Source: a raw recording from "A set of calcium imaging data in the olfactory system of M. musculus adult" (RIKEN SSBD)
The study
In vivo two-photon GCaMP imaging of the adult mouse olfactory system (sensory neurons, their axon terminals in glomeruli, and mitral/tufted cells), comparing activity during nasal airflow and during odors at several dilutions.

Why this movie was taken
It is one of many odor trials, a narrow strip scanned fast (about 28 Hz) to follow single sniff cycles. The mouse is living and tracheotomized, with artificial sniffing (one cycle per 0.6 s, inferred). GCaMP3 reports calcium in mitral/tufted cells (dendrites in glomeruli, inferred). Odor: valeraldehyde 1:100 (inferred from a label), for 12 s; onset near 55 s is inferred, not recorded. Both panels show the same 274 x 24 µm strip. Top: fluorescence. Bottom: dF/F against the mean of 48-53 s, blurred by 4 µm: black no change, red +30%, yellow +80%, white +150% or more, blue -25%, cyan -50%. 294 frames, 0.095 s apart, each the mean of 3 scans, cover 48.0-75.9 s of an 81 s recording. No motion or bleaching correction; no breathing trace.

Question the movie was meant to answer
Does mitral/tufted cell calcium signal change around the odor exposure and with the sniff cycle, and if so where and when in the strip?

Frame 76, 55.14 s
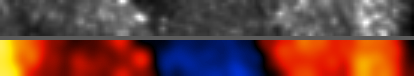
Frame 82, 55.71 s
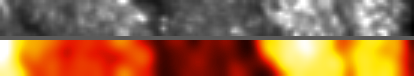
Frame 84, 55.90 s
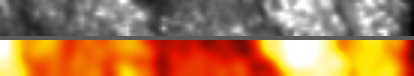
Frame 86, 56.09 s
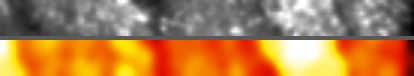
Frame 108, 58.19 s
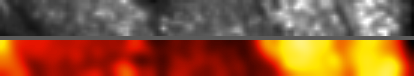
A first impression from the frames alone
The same dendrites are driven tonically at odor onset but pulse with each sniff after offset, at overlapping calcium levels. Seen: in the kymograph the first epoch is a nearly continuous plateau that decays, while the later epoch breaks into clear pulses about 0.6 s apart that deepen toward 73-74 s. The onset peak is somewhat higher, but the decaying onset response passes through the level of the later pulses with much weaker modulation. Inference: slow indicator decay or saturation alone cannot explain the missing rhythm, because the same dendrites follow sniffs later at a similar level. The input probably changes from continuous (high concentration or odor retained in mucus) to airflow-gated (near threshold). A change in local inhibition is also possible.

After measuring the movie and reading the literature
Odor onset blurs sniff rhythm; after-odor pulses restore it
At one glomerulus edge in one mouse, calcium jumped and faded with a weak sniff rhythm when a strong odor arrived, fell almost silent while the odor was probably still on, and returned afterward as larger pulses with every sniff, in all four trials examined.

What cannot be tested here comes first: the movie has no sensory-terminal imaging, dilution series or airflow trace, so the cause is open. What is seen concerns one glomerulus edge in one field, in four trials.

That edge shows three stages in 4 of 4 trials. Calcium rises steeply near 55 s (+22.5 over a baseline of 3.8 in the main trial), fades to about +2 while the odor is presumably still on, and after a neighbor falls it rebuilds as pulses at the 0.6 s sniff period. At the same mean calcium, average sniff modulation is weaker at onset than afterward in 4 of 4 trials, by fitted amplitude (.07-.16 against .22-.27 in the outer 13 µm) and by a phase-free range per cycle (12 of 12 comparisons). The reader's wording is too strong in two ways. The onset is weakly rhythmic, not tonic. And single cycles overlap: in the outer 13 µm, 6 of 14 matched onset cycles reach the smallest after-odor cycle, all in trials 1 and 5; in the next 10 µm, 0 of 10 do. Another glomerulus also has shallow modulation during odor (.13-.20).

A useful control is the far-right glomerulus in trial 1. It collapses during odor too, yet keeps its depth of .22-.28 while falling, so a falling signal or slow indicator does not hide sniffs. Averaging three scans keeps 96% of the rhythm in both epochs, and display blur and gamma act alike on both; excerpting 48-75.9 s cuts off the end of the rebound but cannot create the difference. Clipping, motion and scatter are too small for the main effect. The weak onset rhythm is displaced 125-180 degrees from the later one in 4 of 4 trials, against 38-67 for a reference glomerulus; after scatter subtraction this stands in 3 of 4.

By inference, very strong drive saturates or blocks the sensory neurons, which recover as odor washes out. Adaptation alone is not enough, because the control glomerulus adapts and keeps its rhythm. Release from inhibition by neighbors is nearly as likely. Odor retained in mucus as a continuous onset drive fits poorly with the collapse.

The nearest paper I opened, PMC8059884, shows inhalation-linked glutamate input becoming highly adapting at higher concentration, and uncoupled tonic responses. What may be new is loss and return of sniff locking, with a phase change, in one glomerulus within one trial. The probable source paper could not be read and may already plot it.

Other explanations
1) Bulbar inhibition during odor, released at offset; about 35%. For: a neighbor falls at 67.0-67.3 s just before the rebound, and the right glomeruli go below baseline afterward. Against: PMC8059884 found little evidence for MT suppression without suppressed glutamate. Not excluded.

2) A slowly formed product (acid from aldehyde) or a receptor-level off effect drives the rebound; about 10%. Lead only: PMC13684750 describes aldehyde conversion, with added latencies of about 50-200 ms. Untested here.

3) Indicator saturation or slow decay; under 5%. Against: deconvolution, and the collapsing control glomerulus keeps its depth.

4) Motion, scatter, clipping or averaging; under 3% for the main effect. Scatter could account for most of the trial 3 onset rhythm.

5) Different dendrites mixed in one ROI; not excluded at fine scale, though maps match.

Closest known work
NEAREST, PMC8059884 (opened, passages): glutamate onto MT dendrites. Same: inhalation-linked at low concentration, highly adapting at higher; many tonic responses without respiratory coupling. Differs, and left as new: return of sniff locking after odor offset in the same glomerulus and trial, with a changed phase, which I did not see in the passages read.

PMC3578271 (opened, passages): OFF responses in juxtaglomerular cells and 2% of glomerular regions. Differs: no sniff-resolved modulation in the passages read.

PMC6397952 (opened, passages): M/T cells signaling concentration decrements. Differs: spikes, not dendritic calcium rhythm.

PMC8474650 and PMC4585128 (opened, passages): adaptation of MT output and of peripheral input. Differ: no post-odor sniff-locked rebound in the passages read.

PMC13684750 (opened, passages): aldehyde metabolism, a lead only.

Lecoq 2009 (PMC6666444) and Ghatpande & Reisert 2011 (PMC3098702): not in the open collection, known only from citations.

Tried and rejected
As explanations: clipping and floor, slow indicator, calcium-level dependence on average, motion (first script failed; redone), scatter, chance rhythm, different structures, fitted-phase drift (phase-free range), and a falling trend hiding the rhythm (control glomerulus). Frame averaging (3 scans) keeps 96% of a 0.6 s rhythm equally in both epochs. Also dropped: my earlier claim that the two epochs overlap only in trial 5; the phase-free test shows overlap in trial 1 as well. Phase in x 20-35 is too noisy to use.

